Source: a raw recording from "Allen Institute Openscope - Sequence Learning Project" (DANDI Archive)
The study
Head-fixed mice on a running wheel passively watch three 2 s natural movie clips (A, B, C) while two-photon imaging covers four visual cortical areas at two depths each. Random-order sessions come before and after training sessions in which A-B-C is repeated for 50 min. It asks whether cortical neurons come to predict a learned sequence, and whether this is common to several areas.

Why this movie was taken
It is one of many recordings, an excerpt not chosen for its content and possibly uneventful. Training session, A-B-C repeats 326-336 of 500, 33 min in, one earlier training session on record. Awake female mouse, 128 days old, Cux2-CreERT2;Camk2a-tTA;Ai93; anteromedial visual cortex (AM), single plane 172 µm deep. GCaMP6f in upper-layer excitatory neurons brightens when a cell fires. Left: fluorescence, fixed contrast. Right: dF/F against each pixel's median in this clip, 0% black to +115% white; always-bright cells can look dark there, and flickering speckle is noise. 142 frames, 0-59.32 s, about 0.42 s apart, each averaging 4 raw frames; smoothed; 1.21 µm per pixel. Clips run back to back: A at 0.8 s, B at 2.8 s, C at 4.8 s, and so on every 6 s. Running speed is 0 until about 42 s, then averages 6-24 cm/s per 3 s bin.

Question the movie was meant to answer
Does activity of AM neurons vary with the clips, their fixed order or running, and in which cells and when?

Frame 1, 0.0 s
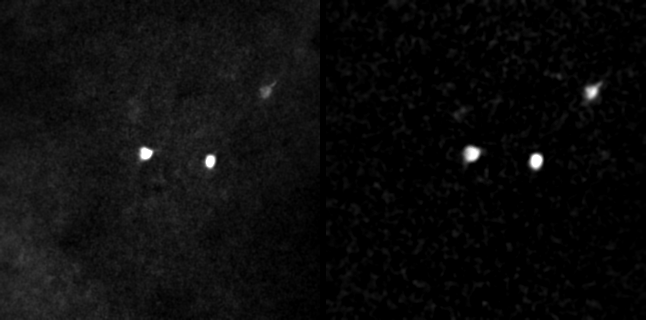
This is layer 2/3 of mouse area AM, a higher visual area that receives input from primary visual cortex and, in other work, also carries signals related to running and behavioural state. Its excitatory pyramidal neurons integrate these inputs on their dendrites under strong local inhibition, so most fire rarely and only a few are active at once. When one spikes, calcium enters through voltage-gated channels and binds GCaMP6f; brightness rises quickly and then decays over several hundred milliseconds, longer after a burst. The mouse has already seen A-B-C hundreds of times today, so cells may follow the content of one clip, its place in the learned order, or the animal's state. Repeats every 6 s, and running after about 42 s, let these be partly separated.

Now the mouse is still and clip C is in its last 0.8 s. Activity is sparse: two compact somata are strongly above their own medians, and a third, weaker one shows a short process, probably a proximal dendrite. The surrounding neuropil and the other cells stay near baseline. These three neurons have therefore fired recently, probably in bursts in the brightest two, but one frame cannot show whether clip C drove them or the firing was spontaneous.

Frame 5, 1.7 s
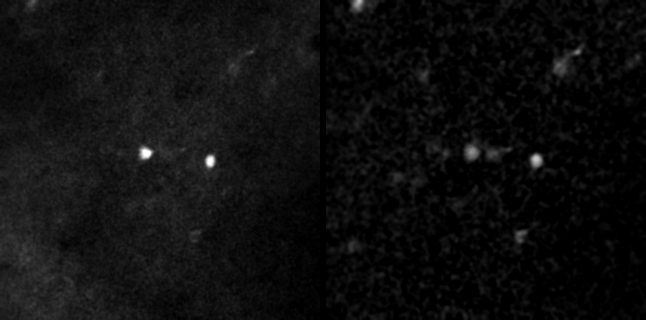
As clip C gives way to A at 0.8 s, activity passes from one small set of layer 2/3 neurons to another. The cell with the short process falls close to baseline by 0.8 s, consistent with calcium clearance and GCaMP6f unbinding after firing stops. A neuron just below the left bright cell fires late in C, reaching about twice its own baseline near 0.4 s, and is almost gone by 1.3 s; its dim centre as it fades fits indicator excluded from the nucleus. A lower-right cell rises more weakly across the switch.

About 0.9 s into A, different cells rise within one 0.42 s step: one at the field edge, clearly the strongest, one with a clear dendrite, one between the two bright somata and one below them. They are candidates for A-driven firing, but one pass cannot exclude spontaneous activity.

The two brightest somata show no new rise and decline slowly while staying bright in raw fluorescence. This fits calcium left over from bursts before the excerpt, clearing slowly; high indicator content could prolong it.

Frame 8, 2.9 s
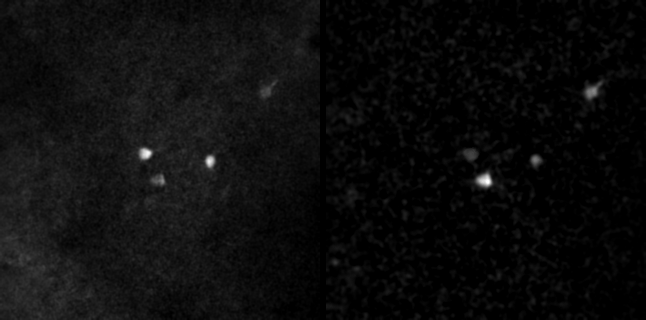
The A-period activity dies away, and two layer 2/3 neurons that were active late in C fire again around the switch from A to B. The edge cell falls to under half by 2.1 s and to baseline by 2.5 s, and the cell below the bright somata fades with it. The cell with a clear dendrite fades more slowly, leaving a faint ring by 2.5 s, consistent with residual calcium signal in cytoplasm around an indicator-poor nucleus. Its firing probably stopped before A ended, so if A drove it, it followed only part of the clip.

At 2.9 s the neuron just below the left bright soma, quiet since 1.3 s, jumps back to the strongest dF/F in the field, probably a burst. The cell with the short process, active at 0.0 s, rises more weakly. B began at 2.8 s, so late A content, B's onset or a learned expectation of B could each explain them, but neither cell is confined to this moment, since both had already fired in C. Sampling at 0.42 s cannot separate these causes.

The two bright somata keep sinking without a new rise, favouring slow calcium clearance after earlier firing, perhaps in strongly expressing cells.

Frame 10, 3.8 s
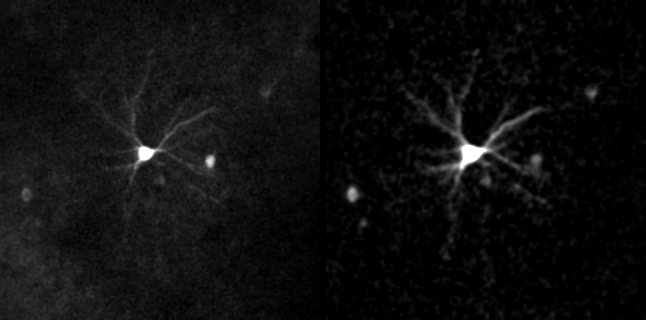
The left bright soma, which had been sinking through A, now fires a strong burst during B. It is up at 3.4 s with faint dendrites, and by 3.8 s its dF/F saturates and dendrites light up on all sides to roughly 100 µm. Firing therefore began early in B and probably continued or intensified. With the branches rising together around the soma, action potentials spreading back into the dendrites and opening calcium channels there are the likeliest cause, though dendritic spikes may contribute. Surrounding neuropil stays dark, so this is one cell's burst rather than a population event.

The neuron just below it is still bright at 3.4 s but has lost more than half its signal by 3.8 s, so its firing was brief and near B's onset; the cell with the short process is also below its peak. A soma far to the left rises by 3.4 s and stays up.

The mouse is still, so running cannot explain these rises. B content is a candidate, but only later repeats can test it.

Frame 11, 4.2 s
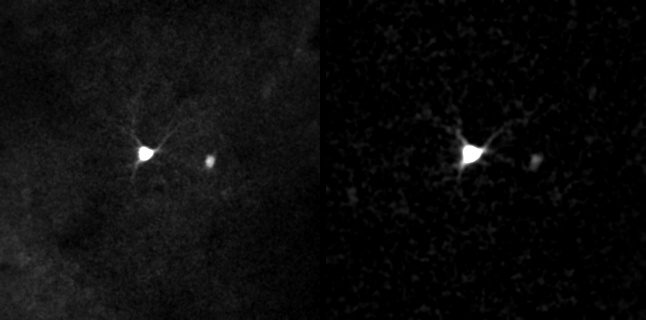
The burst in the left bright neuron has probably stopped or slowed sharply about midway through B, since calcium signal leaves its dendrites within one 0.42 s step. At 4.2 s the distal branches are lost in the noise and only faint stretches near the soma remain, while the soma still saturates the dF/F scale. Thin dendrites have much membrane for their volume, so pumps and exchangers can clear calcium faster than in the soma. Their weaker signal also reaches the noise floor sooner, and saturation hides any somatic decline, so the two rates cannot be compared directly.

The far-left soma and the one above and to the right of the right bright soma also fall to near baseline, so their firing ended too. The right bright soma stays moderately raised, with no clear new rise.

These signals fade before C begins at 4.8 s, so the clip switch did not end them. If B drove the burst, the cell followed part of B, not its whole 2 s.

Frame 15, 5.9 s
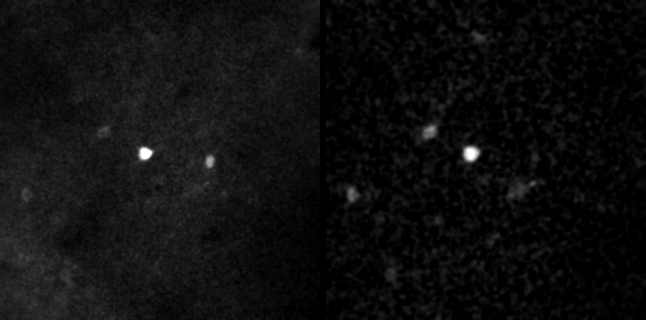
During the first 1.1 s of clip C, the left bright neuron recovers from its B burst while a few other cells fire. Calcium signal is almost gone from its dendrites by 4.6 s, but the soma falls slowly, its saturated area shrinking until 5.9 s. No new rise is visible, so slow clearance fits, perhaps prolonged by abundant indicator buffering calcium.

The far-left soma, near baseline at 4.6 s, rises by 5.0 s and stays up. As it also rose early in B, it may respond to clip onsets or fire spontaneously. A cell just below the left soma rises weakly at 5.5 s and fades. At 5.9 s a neuron on the other side of it and a diffuse patch below the right bright soma appear.

This is almost the phase of C at 0.0 s. The left soma is high both times, so its initial brightness could be residue of an unseen B burst. The right soma is now near its median, weakening a fixed C response.

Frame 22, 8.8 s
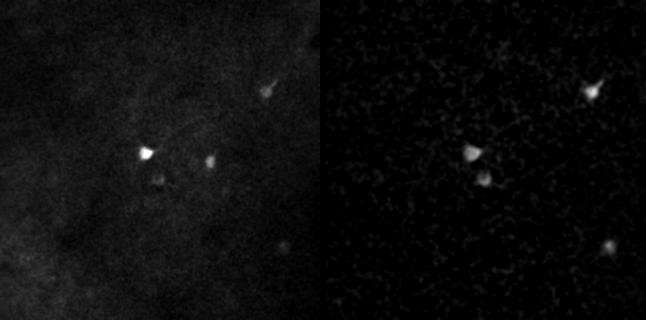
Across A and into B, several layer 2/3 neurons fire at phases close to those of the previous repeat, the first hint of locking to the sequence. The edge cell at the top of the field rises again about 1 s into A, as it did one cycle earlier. At 8.8 s, as B begins, the neuron just below the left soma fires again, as it did at 2.9 s, and its partner with the short process fires too, now more strongly. Late A content, B's onset or learned order could still drive both. The late-C firing both showed at 0.0-0.4 s did not recur, so that moment is less reliable.

The cell up and to the left of the left bright soma stays active to 6.3 s in late C, fades by 6.7 s and rises weakly once more in A; it was not active in the previous late C. A lower-right cell builds from about 8.0 s to 8.8 s. It also rose at the earlier C-to-A switch, so its timing is loose.

The left soma's burst signal decays until about 8.0 s, then turns slightly upward by 8.4-8.8 s, suggesting renewed firing that may precede B. Running is still zero, so it cannot explain these rises.

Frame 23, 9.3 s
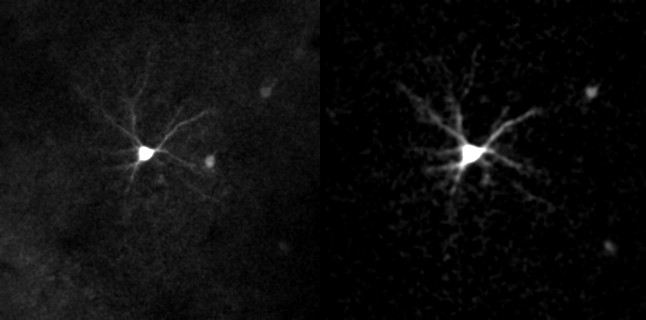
The left bright neuron bursts again early in B, one cycle after its last burst, which strengthens the case that its firing is tied to the sequence. In one 0.42 s step its soma goes from moderate to saturated dF/F and its dendrites light up in every direction, as expected if a train of action potentials spreads back through the whole arbor. Neuropil around it stays dark, so the drive is again selective for this cell.

Full dendritic signal arrives about 0.5 s into B; last time the branches were only faint at 0.6 s and full at 1.0 s. The burst therefore started earlier or was stronger at onset. That could be trial-to-trial variability or earlier recruitment, perhaps linked to the pre-B upturn, but two repeats cannot show anticipation.

The neuron just below is almost back to baseline, and the one with the short process is fading, so both again fired briefly, before this burst peaked. The mouse is still not running.

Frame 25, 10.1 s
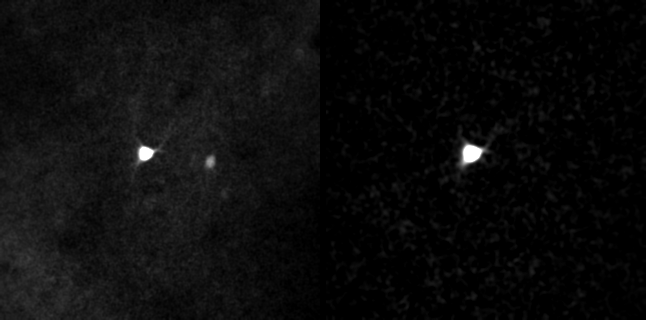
The left bright neuron's second burst winds down at almost the same point in B as its first. Its dendrites are still lit at 9.7 s, though dimmer and with the far branches breaking up. By 10.1 s, 1.3 s into B, only stubs near the soma remain, while the soma still saturates dF/F. In the first repeat the branches faded between 1.0 and 1.4 s into B. Dendritic signal therefore varied in its rise but fell at a similar phase, with firing probably slowing before 9.7 s and nearly over by 10.1 s. Drive from a particular stretch of B could explain this, although adaptation or recruited inhibition could also end a burst; two repeats cannot separate them.

The cell with the short process and the lower-right cell both return to baseline, so no other clear activity outlasts the burst. The right bright soma is bright in raw fluorescence but near its own median, which fits high resting indicator signal rather than current firing.

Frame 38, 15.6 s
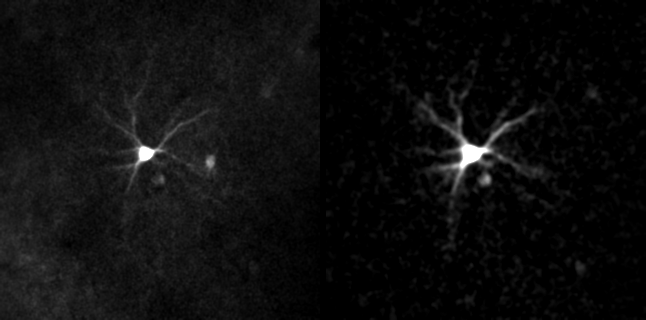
The left bright neuron bursts in B for a third consecutive repeat, strongly supporting a tie to the sequence. Between bursts its soma decays through C and A, reaching its lowest level at 14.7 s. By 15.1 s, only 0.3 s into B, the soma is near saturation and dendrites are already lit, the clearest early start so far; by 15.6 s the whole arbor carries calcium signal while the neuropil stays dark. The decay has no upturn before B, so the rise at 8.4-8.8 s was not a consistent anticipatory signal. B content is the simpler explanation, although a fixed order cannot separate it from B's learned position.

The neuron just below fires around the A-to-B switch again, bright at 14.7 s and peaking at 15.1 s, so late A or expectation remains possible; frame averaging may straddle B's onset. It also fires clearly at 11.4 s, 0.6 s into C, fading by 11.8 s. A weak rise came at the same phase one cycle earlier, so it may have a second preferred moment. A cell near the lower-left corner fires once, late in A. The mouse remains still.

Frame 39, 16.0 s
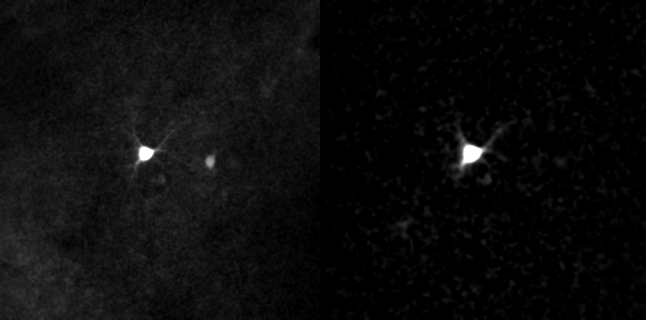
The left bright neuron ends its third B burst at nearly the same phase as the first two. Within one step, dendritic calcium signal falls from the whole arbor to the first stretches of the two upper branches and a stub below the soma, while the soma still saturates dF/F, hiding any decline there. The main loss came 1.0-1.4, 0.9-1.3 and now 0.8-1.2 s into B, windows that overlap but creep earlier. Firing probably slowed shortly before, since the indicator lags spikes. The starts crept earlier too, from about 0.6 s into B in the first repeat to 0.3 s or less now, so dendritic signal was clear for a similar 0.8-0.9 s or so in each. A burst of roughly fixed length, ended by the cell's own adaptation or by inhibition it recruits, therefore fits at least as well as an end set by one stretch of B. Sampling at 0.42 s cannot decide.

The neuron just below fades to a faint patch, so its firing, though longer than last time, has also stopped before mid-B. A very weak patch far below and left is near noise level and is not yet evidence of another active cell.

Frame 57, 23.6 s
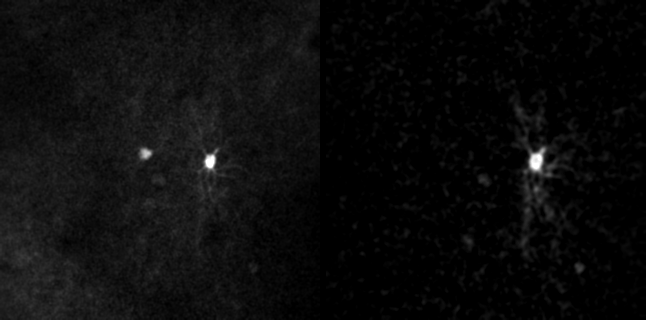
The left bright neuron skips its burst in the fourth B, so its tie to the sequence is probabilistic. Its soma keeps sinking from 0.2 to 1.5 s into B, with no lit dendrites, whereas earlier bursts left it saturated at the later phase; a comparable burst between these times should have left a trace. The same clip in the same order was therefore not enough, and adaptation, inhibition or internal state could explain the failure.

The neuron just below still fires around the A-to-B switch at 21.0 s, so its activity does not depend on that burst. It also fires strongly at the C-to-A switch (18.9 s) and more weakly late in B, so it is not selective for one transition. A far-left soma rises late in B and is gone by 23.6 s, and a lower-right soma is bright across the B-to-C switch.

The right bright neuron, only faintly raised in A at 19.8 s, now bursts 0.8 s into C. Dendrites about 80 µm above and 110 µm below its soma carry calcium signal, probably from backpropagating spikes. It was raised in C at 0.0 s but not at 5.9 s, so C may drive it unreliably. The mouse is still, so running is not required.

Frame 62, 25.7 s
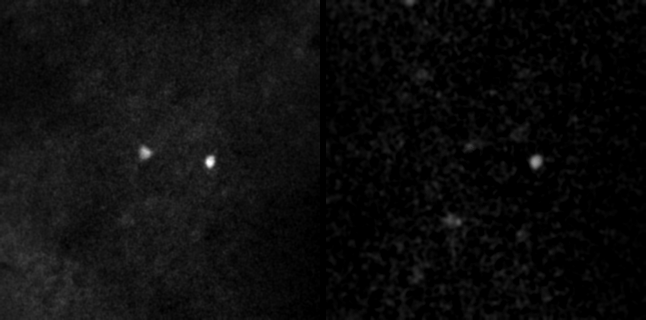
The right bright neuron's C burst ends, and its dendrites lose calcium signal much sooner than its soma. At 24.0 s, 1.2 s into C, the side branches have faded while those above and below stay lit; by 24.4 s only a stub remains, so firing had probably slowed or stopped before A began at 24.8 s. The somatic center, slightly dim at 23.6 s, fills by 24.0 s, and the whole soma then declines into A. This suggests calcium reaching indicator inside the nucleus, where it enters late and clears slowly, which could help explain this bright cell's long decay, though saturation hides the peak.

A neuron farther below rises to 24.0-24.4 s and is gone by 24.8 s, a brief response in C. A different nearby neuron is weakly active 0.4-0.9 s into A; it lies about 80 µm from the A-period cell seen below the bright somata at 1.7 s, so it is a separate cell. Widespread faint patches at 25.7 s are too weak to establish a population response. The mouse is still stationary.

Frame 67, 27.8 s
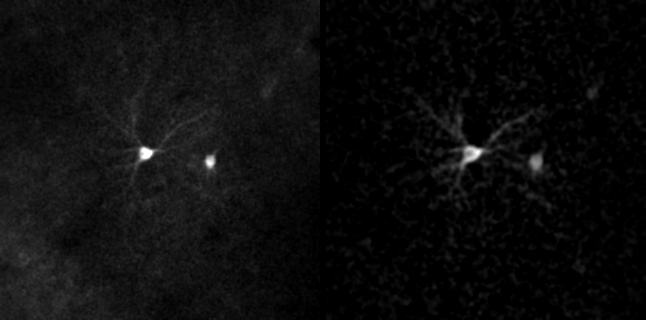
The left bright neuron bursts again in the fifth B, so the previous skip was not a lasting loss of response. It is still quiet 0.5 s into B, but at 1.0 s its soma and dendritic arbor carry calcium signal, less than half as strong in the dendrites as at the earlier peaks. This start is the latest so far, and the arbor is lit near the phase when earlier bursts began to fade. The slightly dim somatic center fits calcium rising in cytoplasm before the nucleus, as expected soon after onset.

The neuron just below fires at the A-to-B switch once more, already raised at 26.9 s and nearly gone by 27.3 s, before the burst. A cell above the right bright soma is active briefly alongside it. The right soma, after decaying through A, turns upward at 27.3 s and is brighter with a short process by 27.8 s, so it probably fires in B too and is not selective for C. Earlier, about 1.3 s into A, the upper-edge cell was active again, near its phase in the first two repeats. The mouse remains still.

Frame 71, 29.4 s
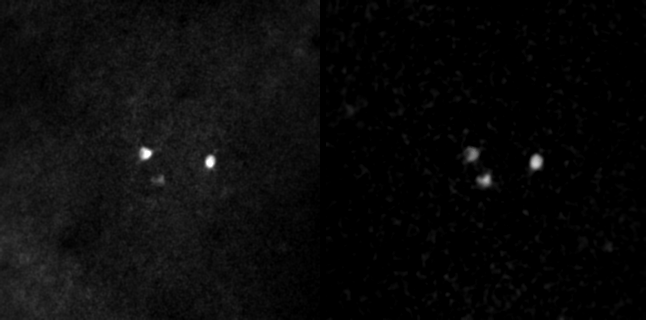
The left neuron's fifth B burst ends later than before, so its offset is not locked to one moment of B. Its arbor is dimmer but still traceable at 28.2 s, 1.4 s into B, and gone by 28.6 s; earlier bursts had lost most dendritic signal by 1.2-1.4 s. A late start followed by a late end fits a burst of roughly fixed length, under a second, better than an end set by one stretch of the clip. Its soma is well below saturation by 29.0 s, unlike after the first burst, so it probably fired fewer spikes.

The right neuron does burst in B: by 28.2 s its soma saturates and dendrites below it light up, then fade before or around C's onset at 28.8 s. It therefore has no fixed preference for C, and state or spontaneous drive remains possible.

The neuron just below the left soma fires 0.6 s into C, the same phase as at 11.4 s, supporting a second preferred moment. The cell with the short process, active at B's start in the first two repeats, now peaks late, at 28.2 s, and fades. The mouse is still stationary.

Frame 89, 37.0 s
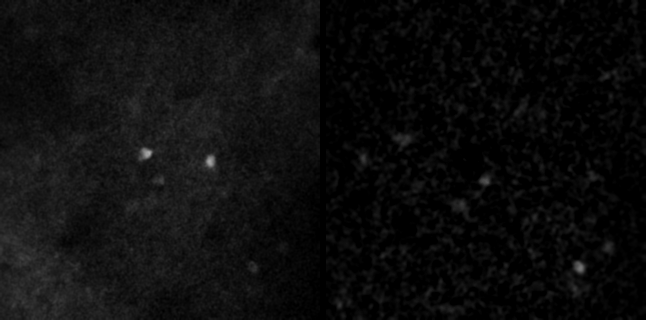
The left bright neuron misses its B burst for the second time in six repeats, while the neuron just below keeps its A-to-B timing. The left soma stays near its resting level 0.4 and 1.7 s into B, although earlier bursts left it bright at the later phase. Its lower neighbour fires strongly at 32.8-33.2 s and is gone by 34.1 s, so its input near the switch appears intact. The failure is therefore probably specific to the left cell, through its own excitability or inputs rather than a network-wide loss of drive. The neighbour then fires almost as strongly at 36.6 s, at the end of C, as it did at the C-to-A switch at 0.4 and 18.9 s, so it has at least three recurring moments in the cycle.

The right soma finishes clearing its calcium signal by about 34 s and shows no new burst in B or C, confirming that its firing is irregular. In A, the upper-edge cell is strongly active at 31.6-32.0 s, close to its earlier A phase, strengthening its case as a sequence-linked cell. Other cells near the lower edge fire singly in late C and mid-C, without an established pattern. By 37.0 s a lower-right cell is active. The mouse has still not run, so these differences arise without locomotion.

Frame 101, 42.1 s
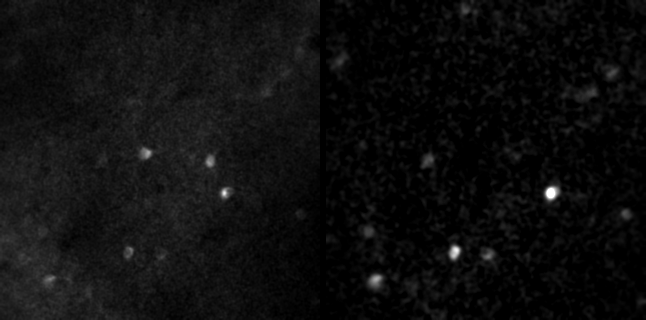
The left bright neuron misses B for the third time in seven repeats: its soma is at its resting level 0.7 and 1.6 s into B. Three of its last four Bs have failed, which would fit adaptation or a change in state. The lower neighbour's switch response is also absent throughout B, and it stays silent into C, so both cells have now lost their B-related firing.

Other layer 2/3 cells become active instead. From about 37 s usually two to six cells are raised at once, where one or none was typical before. A lower-right cell fires through A, and the neuron with the short process is active late in A and again late in B, with clear processes, so it still favours the time around B. A cell below and to the right of the right bright soma fires at 39.1 s, is very bright by 40.4 s, dips at 41.2 s and rises further at 42.1 s, suggesting several bouts of firing. A small cell just below the silent neighbour rises weakly in C, and the upper-edge cell flares at C's onset. By 42.1 s several lower-left cells join in. Running starts around now, but this recruitment began about 5 s before it, so rising arousal ahead of movement is a possible cause, as is chance.

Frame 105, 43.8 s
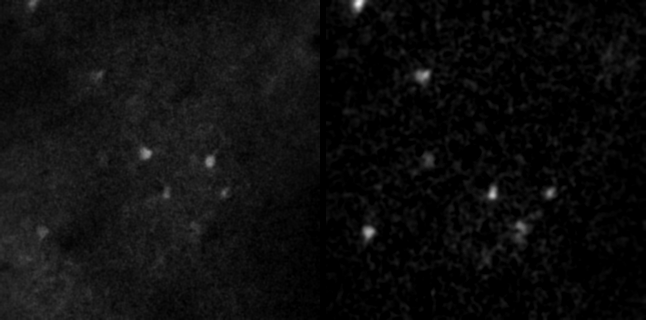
Recruitment peaks as running starts and then turns over: about nine layer 2/3 cells are raised at once at 42.5 s, the most so far, but four or so by 43 s, so this is not a sustained field-wide rise. One set of neurons falls silent as another becomes active across the C-to-A switch at 42.8 s. Two of the cells active near the lower left fade by 42.9 s. A third dims, then brightens again by 43.8 s. A neuron about 50 µm left of the left bright soma peaks at 42.5-42.9 s; it is a different cell from the lower neighbour, which remains silent.

The very bright cell flares again at 42.9 s, its largest signal, showing renewed firing, then clears most of its calcium signal by 43.8 s.

One second into A, the upper-edge cell fires more strongly than in any earlier repeat, together with an upper-left cell, one below and between the bright somata, and a patch farther below. The edge, upper-left and lower cells were also raised at this phase at 1.7 s, when the mouse was still, so A content or sequence position probably recruits some of them with or without running. Both bright somata stay at rest, and neuropil remains low.

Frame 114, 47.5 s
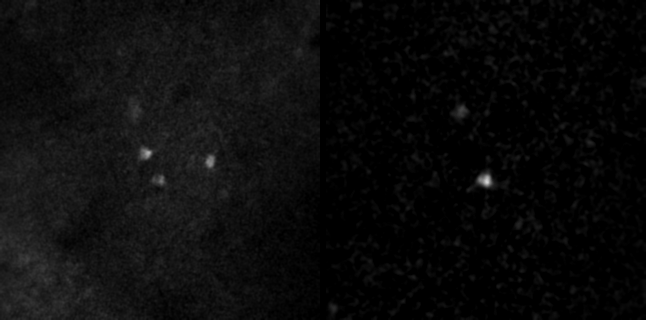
Running continues without sustained activation of this layer 2/3 population. The A-recruited cells mostly fall silent by 44.6 s; the patch farther below resolves into a compact soma late in A, then clears through B. By 46.3 s, 1.5 s into B, the field is almost quiet although the mouse is running faster than before.

The left bright neuron shows no burst 0.2, 0.6 or 1.5 s into B, its fourth miss in eight repeats, so running has not restored its response. A rise of about 10% near 0.6-1.1 s is close to noise and lights no dendrites; at most it marks a few spikes. Its lower neighbour is also silent around the A-to-B switch, but rises 0.3 s into C and becomes the brightest cell by 0.7 s, with a short process. This is the phase of its firing at 11.4 and 29.4 s, which strengthens that preferred moment; losing one response while keeping the other suggests changed input or gating at the switch rather than lost excitability. That change began before running.

A cell above the left soma fires briefly at C's onset. The upper-edge cell flares then too, as it did one repeat earlier, so besides its usual A phase it has begun to respond as C starts.

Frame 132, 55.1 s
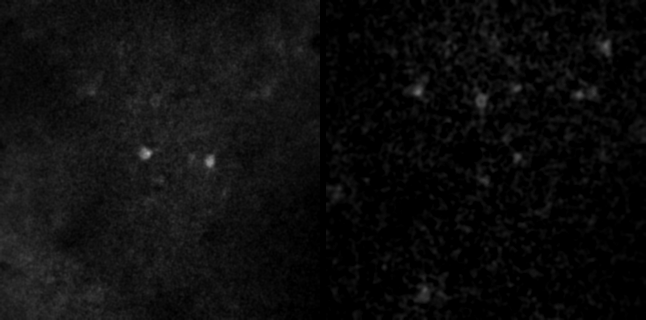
Firing becomes sparse again through the ninth repeat while the mouse runs at its fastest, usually one cell or none at a time. Many layer 2/3 cells then rise together across the C-to-A switch, from 54.7 s, an upper-left cell most strongly, and the weak group is broader at 55.1 s. One soma above the bright pair shows a ring and a short process; others lie toward the upper right and lower edge. The diffuse background rises by about 1% at the same time without sideways shift of the tissue. Similar diffuse rises came around A while the mouse was still, so weak shared input is plausible, though movement in depth cannot be excluded.

An upper-right cell is also raised through the previous A, supporting a loose A preference, and the small cell below the lower neighbour fires about 1 s into A again. A compact lower soma fires late in C, peaking at 48.4 s, and again late in B (52.6 s), so it has no single preferred phase.

The left bright neuron shows no burst 0.5 or 1.8 s into B, its fourth consecutive miss, which favours a lasting change that began before running. Its lower neighbour rises weakly just after B's onset (50.9 s) and early in C, then more strongly at the end of C (54.7 s), so it remains excitable and its switch response may be partly returning.

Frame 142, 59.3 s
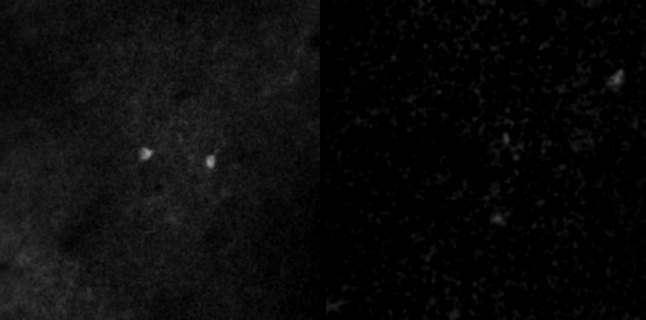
Layer 2/3 firing passes briefly from cell to cell while the mouse slows, with no lasting population activation. The weak shared rise at 55.1 s has mostly faded by 56.0 s, while the upper-edge cell fires 0.7-1.2 s into A, its usual phase. Several weak cells appear with a raised background again at 58.1 s; weak shared input or movement in depth could contribute.

Late in A, a cell above the left bright soma becomes active, along with the small cell just below the usual lower neighbour, which itself stays silent through this switch. The upper one strengthens by 0.4 s into B, while the small one is gone. The neuron with the short process, which fired at B's start in the first repeats, is active through B and fading by 58.5 s, so its loose B preference survives running. A neuron between the bright somata rises from weak to very bright late in B, with a short process, then nearly clears by 59.3 s, consistent with a short burst.

The left bright neuron misses its fifth B in a row, six in ten overall. Its B-timed firing was therefore real but unstable. Its loss began before running, so locomotion did not start it; adaptation or changing state is likelier, and fixed order still cannot separate content from expectation.

